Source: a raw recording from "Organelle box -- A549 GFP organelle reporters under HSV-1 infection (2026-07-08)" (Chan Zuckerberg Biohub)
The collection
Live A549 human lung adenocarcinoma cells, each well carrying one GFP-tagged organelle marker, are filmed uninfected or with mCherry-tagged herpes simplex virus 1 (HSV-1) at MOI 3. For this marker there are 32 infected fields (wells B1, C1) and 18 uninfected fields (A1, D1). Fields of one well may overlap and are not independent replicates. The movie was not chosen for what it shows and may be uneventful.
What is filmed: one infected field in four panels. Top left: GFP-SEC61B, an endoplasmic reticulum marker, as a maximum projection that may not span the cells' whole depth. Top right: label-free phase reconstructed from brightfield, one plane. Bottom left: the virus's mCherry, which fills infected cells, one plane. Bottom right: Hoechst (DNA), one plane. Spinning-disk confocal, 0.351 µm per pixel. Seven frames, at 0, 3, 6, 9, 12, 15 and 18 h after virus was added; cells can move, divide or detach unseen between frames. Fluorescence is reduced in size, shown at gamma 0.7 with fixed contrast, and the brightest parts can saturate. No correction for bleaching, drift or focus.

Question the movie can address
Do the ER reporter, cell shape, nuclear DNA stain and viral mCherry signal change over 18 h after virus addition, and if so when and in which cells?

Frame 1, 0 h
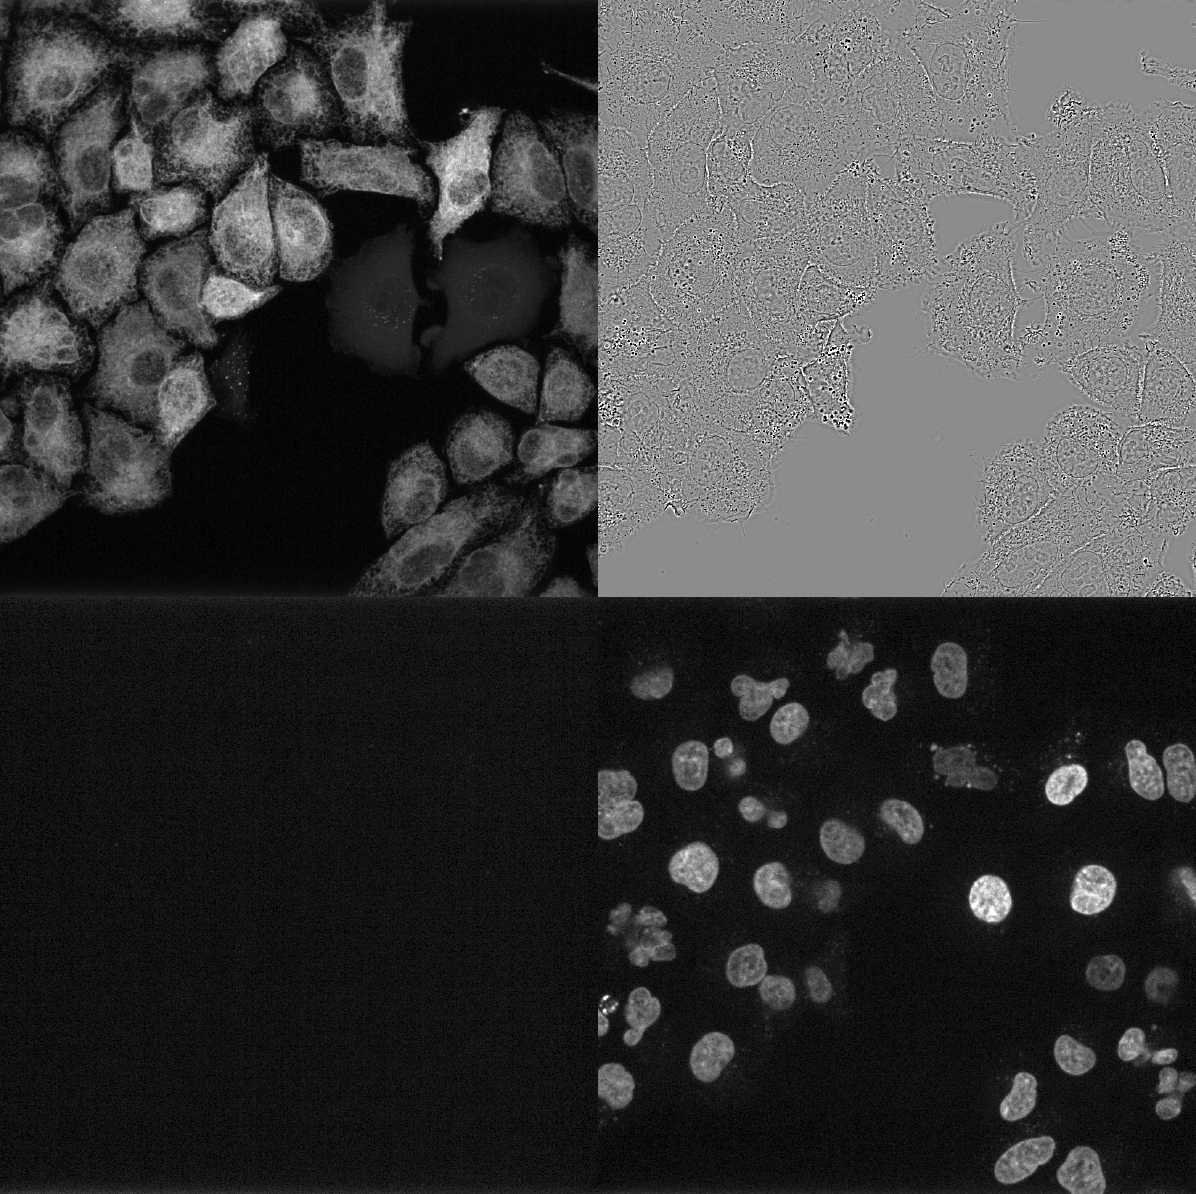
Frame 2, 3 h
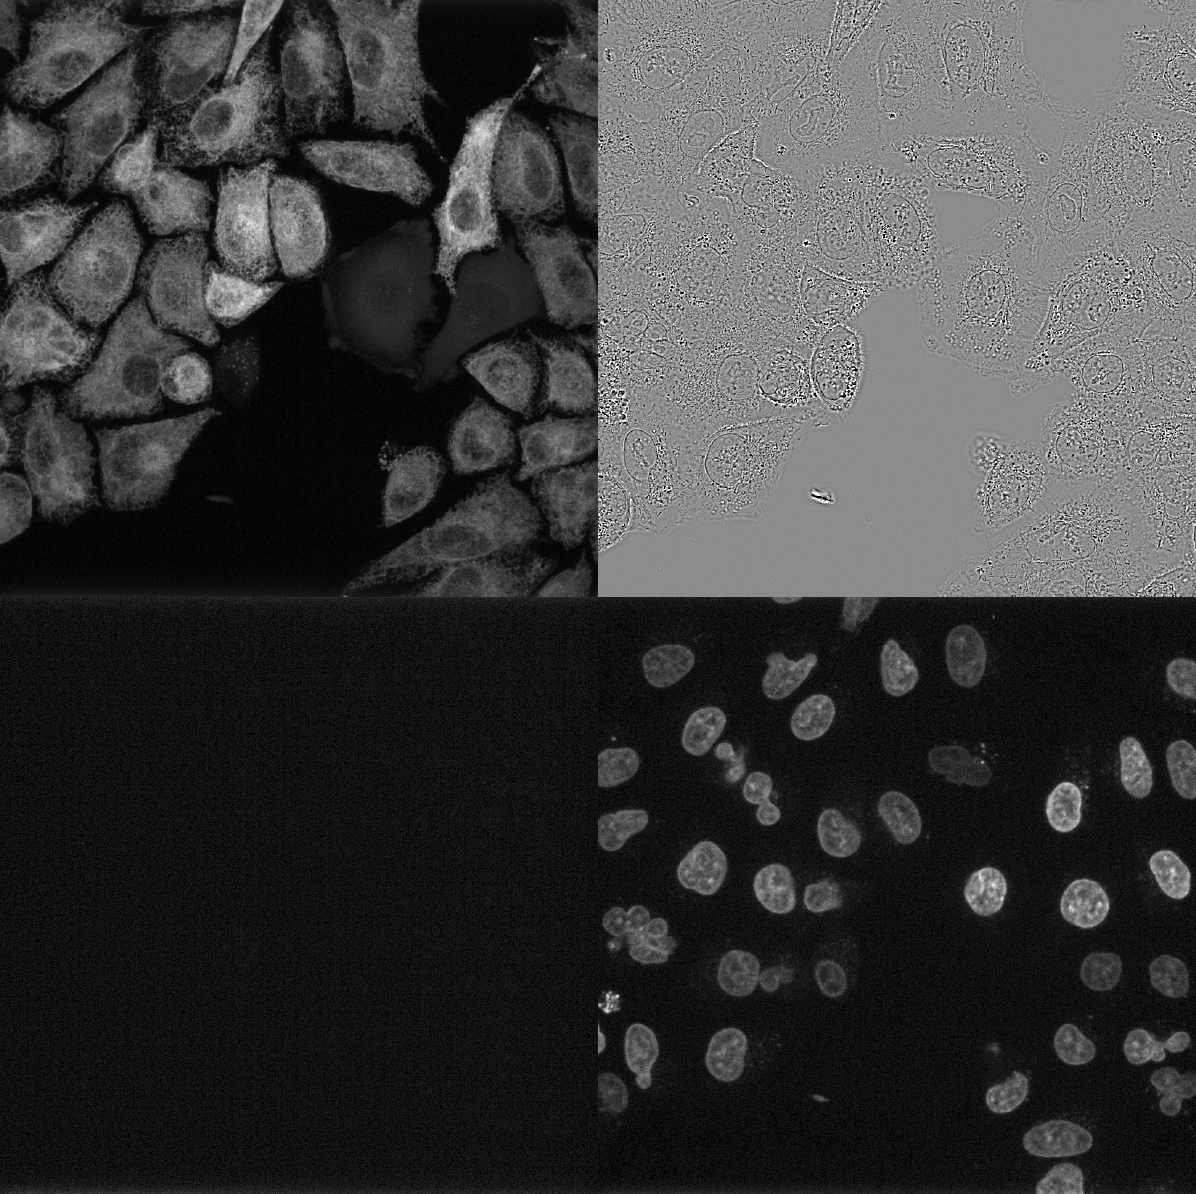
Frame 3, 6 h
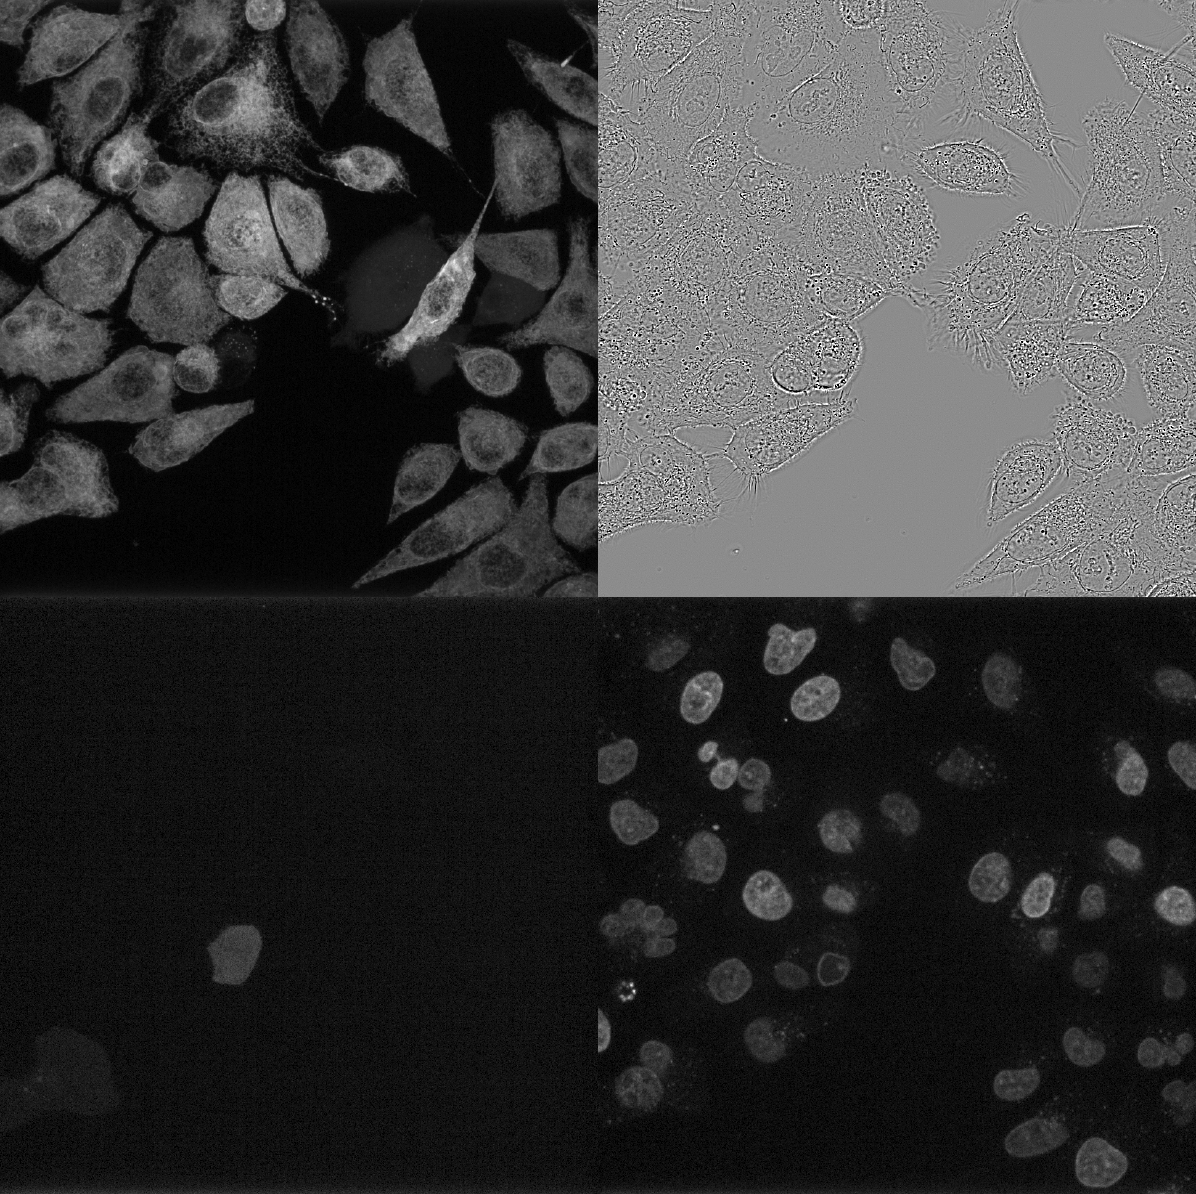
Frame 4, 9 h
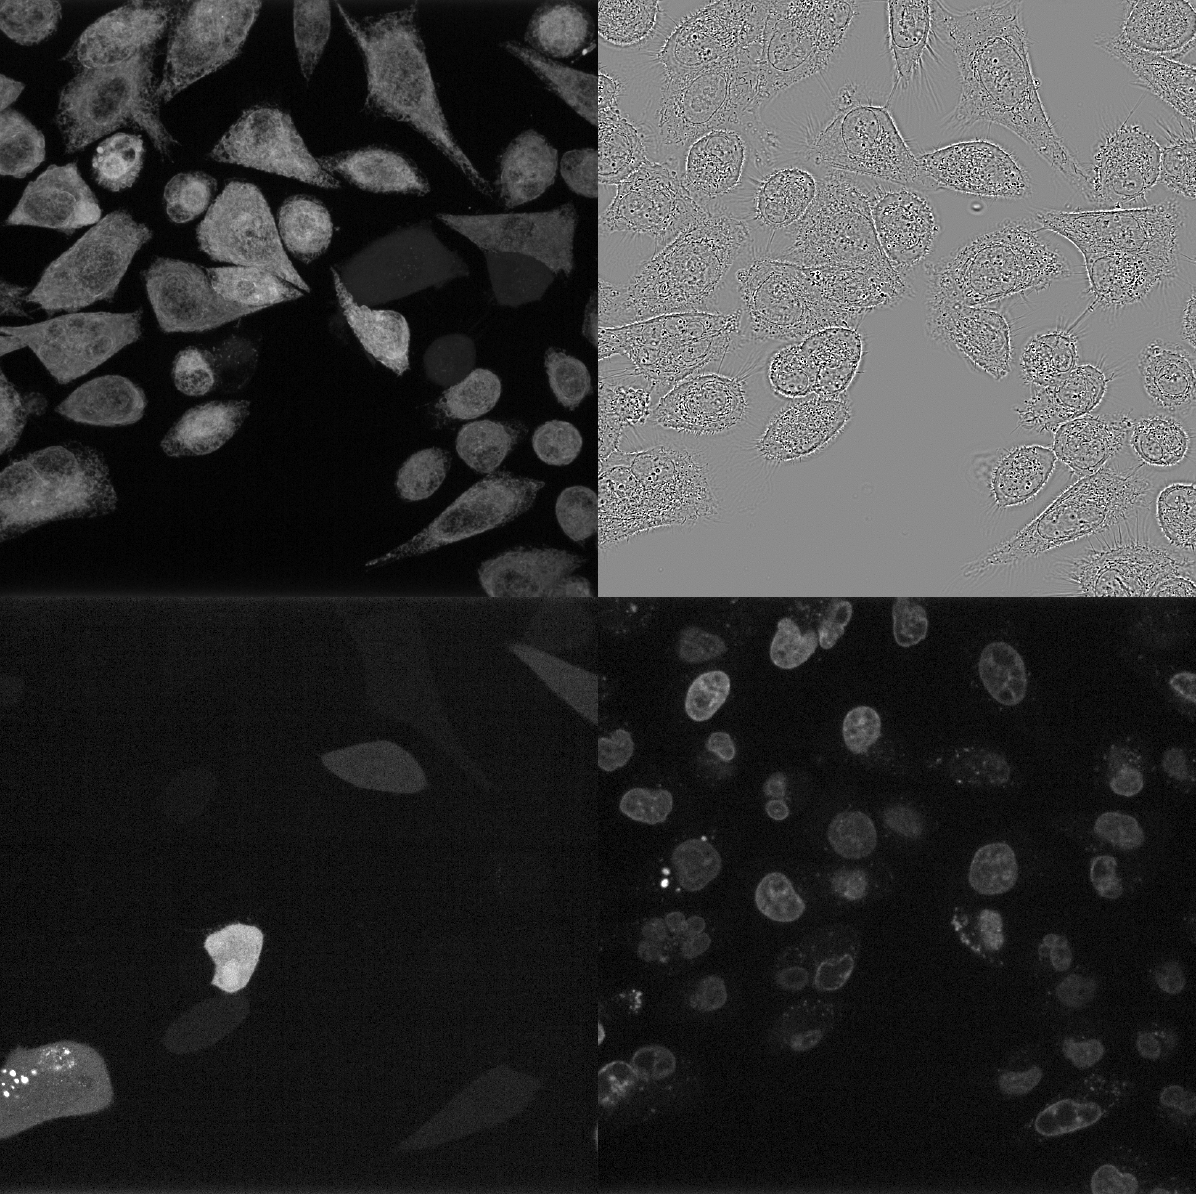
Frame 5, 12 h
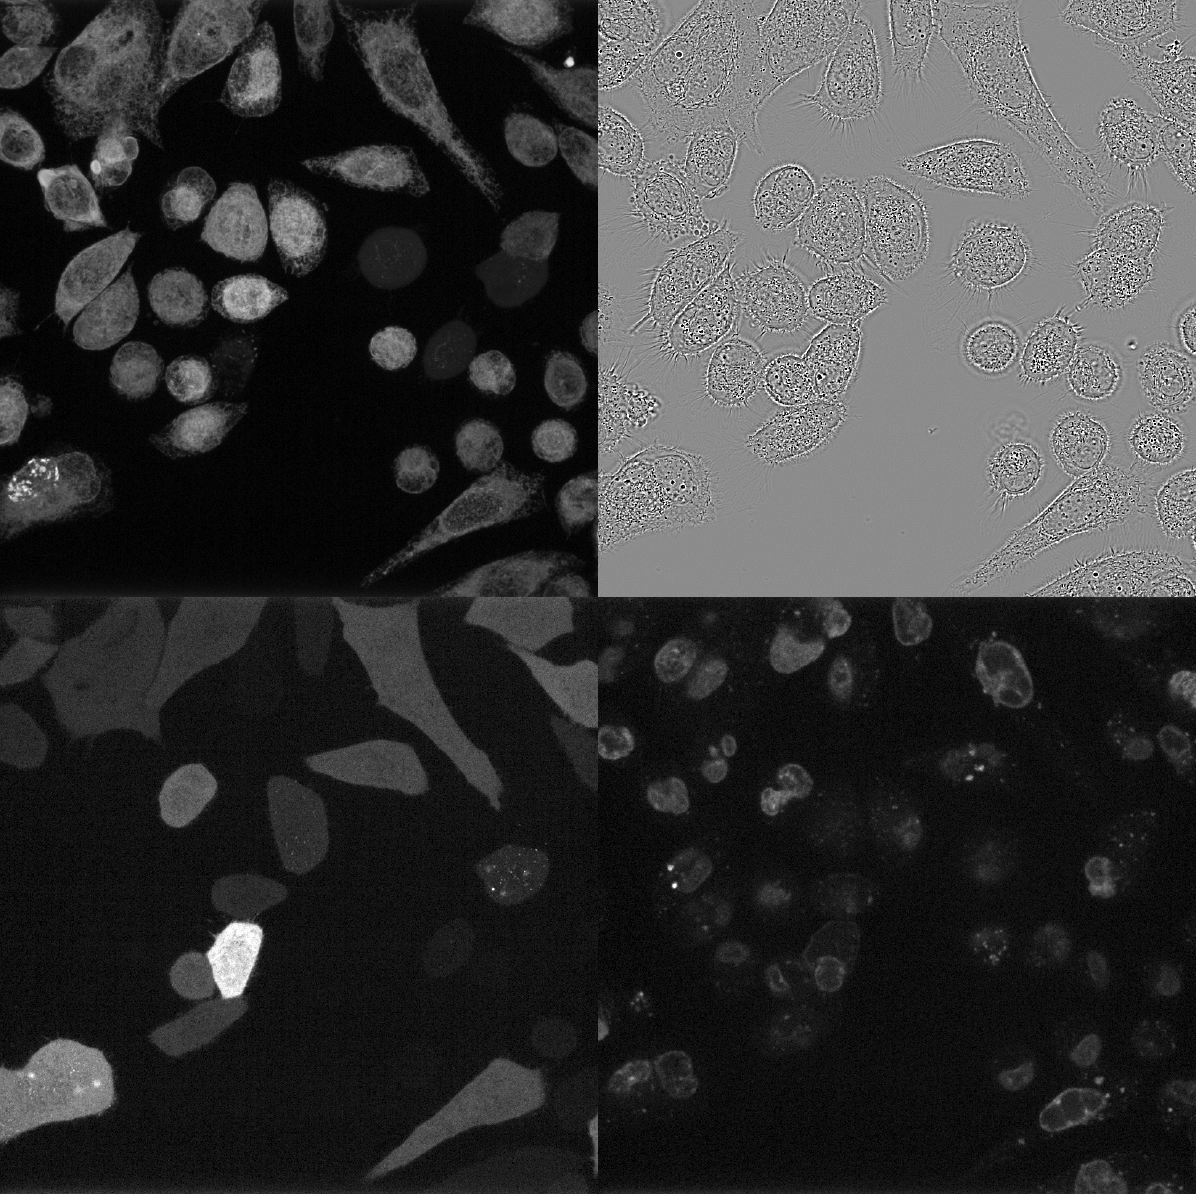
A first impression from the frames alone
Most cells contract hours before viral mCherry becomes detectable. Seen: SEC61B-covered area falls from about 68% (3 h) to 60% (6 h) and 47% (9 h), while only two cells are positive at 6 h and about twelve at 9 h. Many round cells turn positive only at 12-18 h, and the small neighbour rounds at 3 h but turns positive at 12 h. The notes report that two uninfected fields keep spreading. Known: HSV-1 tegument and immediate-early proteins act before strong reporter output. Inference: retraction is an early effect of entry, or a signal from infected neighbours acting on cells not yet expressing virus. It could also be an effect of the inoculum.

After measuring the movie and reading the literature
Some cells shrink before the viral reporter shows
In wells given herpes simplex virus, half of the followed lung cells (33 of 65) lost more than a fifth of their area between 3 and 9 hours, and 24 of those 33 did not yet show the virus's red reporter; whether those cells were already infected was not tested.

The link from shrinkage to infection in cells lacking the reporter is untested, and one test of it came out negative: shrunken reporter-negative cells later turned red no more often (13 of 17) than unshrunken ones (15 of 16). No immediate-early stain, inactivated virus or documented mock inoculum exists. What follows is timing, not cause.

In wells given mCherry-HSV-1, A549 cells pull in between 3 and 9 h. ER-covered area in the main field falls from 69% to 61% to 48% at 3, 6 and 9 h, close to the first reader's numbers and stable across thresholds, without ER dimming or loss of nuclei, and with rounding in phase. All four infected fields stand at 0.66-0.72 of starting area at 9 h; the two uninfected fields opened reach 1.17 and 1.67. Only two wells per condition are independent.

Tracking nuclei from 3 to 9 h and assigning each its share of ER area narrows the claim. Of 65 infected-well cells, 33 lost more than 20%; 24 of the 33 were still mCherry-negative at 9 h. Among negative cells 24 of 49 shrank (median ratio 0.80), against 5 of 25 controls (1.19). So contraction before detectable mCherry is real but is shown for about half of the cells, not most, and at 6 h the per-cell measure does not separate infected wells from controls (24 of 65 against 6 of 25). Positive cells shrank more (0.69).

The reporter is late. It covers 18-41% of ER area at 9 h and 86-96% at 18 h. Of 38 isolated cells negative at 9 h, 34 turned positive by 18 h, though late ones may be second-round infections. The two named cells behave as described: the neighbour is round at 3 h and bright only at 12 h; the former migrating cell is contracted by 9 h and detectable from 15 h.

The simplest explanation is early cytopathic effect in infected cells with a slow, uneven reporter (about 70%). Onset differences above 3 h are published for an mCherry HSV-1 (PMC5671993). Hoechst rims gave no independent sign of infection. A delayed soluble inoculum effect stays open; a neighbour signal is less likely, since one field contracted by about a fifth from 3 to 6 h with 0.2% of ER area positive.

Projection and excerpting do not explain the opposite area trends, but single-plane mCherry and 3 h sampling blur each lag. Left as new is only the descriptive area-to-reporter timing in A549. Practical lesson: here, lack of mCherry at 9 h is not evidence of an uninfected cell.

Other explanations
1. Inoculum or virus-stock medium (about 17%). For: field-wide; no mock inoculum documented; shrinkage does not predict conversion. Against: three of four infected fields had not shrunk at 3 h (1.03, 1.03, 1.04; the fourth 0.88); a delayed soluble effect stays open.
2. Signal from infected neighbours on uninfected cells (about 10%). For: bystander p-ERK is published for HSV-1; shrinkage does not predict conversion. Against: field C_1_11 fell from 1.04 to 0.81 of its starting area between 3 and 6 h with 0.2% of ER area positive; reporter-dark sources are not excluded.
3. Reporter insensitivity or single-plane sampling alone (about 2% as sole cause; it contributes to the best explanation and lengthens the lag). Against a geometric miss: round cells are later detected in the same plane.
4. Measurement artefact (about 1% at field level). Against: thresholds, ER intensity, nucleus counts and phase. Individual-cell ratios do carry error: 5 of 25 controls read as shrunk.

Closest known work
NEAREST: PMC5671993 (opened by passages). HSV-1 with CMV-driven mCherry, Vero, MOI 5, time-lapse; onset differs by more than 3 h between cells. Same: asynchronous reporter onset. Differs: no cell-shape measurement in the passages read. Left as new: only the descriptive timing of area loss against reporter onset in A549.
PMC5381265 (opened by passages): feline herpesvirus 1 impedance; infected wells fall with rounding, earlier at higher MOI, while mock wells rise. It cites, by title only and not opened by me, HSV-1 cytopathic effect in Vero as early as 4 h; its text describes that as swelling, not contraction.
PMC6249643 (opened by passages): HSV-1-GFP, HeLa, MOI 10; CPE from 8-10 h on, 8 h being the first sample after 0 h. No shape-to-reporter lag.
PMC6570482 (opened by passages): single-cell HSV-1; ICP4-negative cells can be abortively infected with low viral transcripts.
PMC10374626 (opened by passages): HSV-1 in HeLa and A549; reorganisation in HeLa from 6 h, bystander p-ERK; no area-to-reporter lag in the passages read.
PMC5850386 (opened by passages): review of alphaherpesvirus US3 and actin; possible mechanism, untested here.

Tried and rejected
Went against the reading: (a) per-cell shrinkage >20% at 6 h, 24 of 65 infected-well against 6 of 25 controls, no clear difference; (b) shrinkage does not predict later mCherry, 13 of 17 against 15 of 16; (c) Hoechst rims in mCherry-negative nuclei at 9 h equal controls (1.01 and 1.01), though the measure finds positive nuclei at 18 h (1.54 against 0.99 in controls); (d) area at 9 h against mCherry at 9-18 h, rho -0.23 to -0.26, p 0.052-0.098, not significant; (e) mCherry-positive cells shrank more than negative ones, 0.69 against 0.80, so some shrinkage goes with expression; (f) 4 of 38 isolated and 4 of 17 shrunken negative cells never turned positive by 18 h.
Discarded: lower Hoechst in negative nuclei (focus confound, single plane); half-maximum areas in confluent frames (merged); first nucleus counts with a bottom-edge artefact (redone); absolute µm2 (pixel size doubled in my script), so ratios only.
Excerpting: the ER panel is a maximum projection, so footprint is fair but height is unseen; mCherry and Hoechst are single planes; 3 h sampling bounds each lag only to within 3 h at either end; gamma 0.7 was inverted for intensities. None makes area fall in infected and rise in control fields, but single-plane mCherry can delay apparent onset.
Selection: tracked cells are those with segmentable, off-edge nuclei; the two named cells were picked by the first reader.

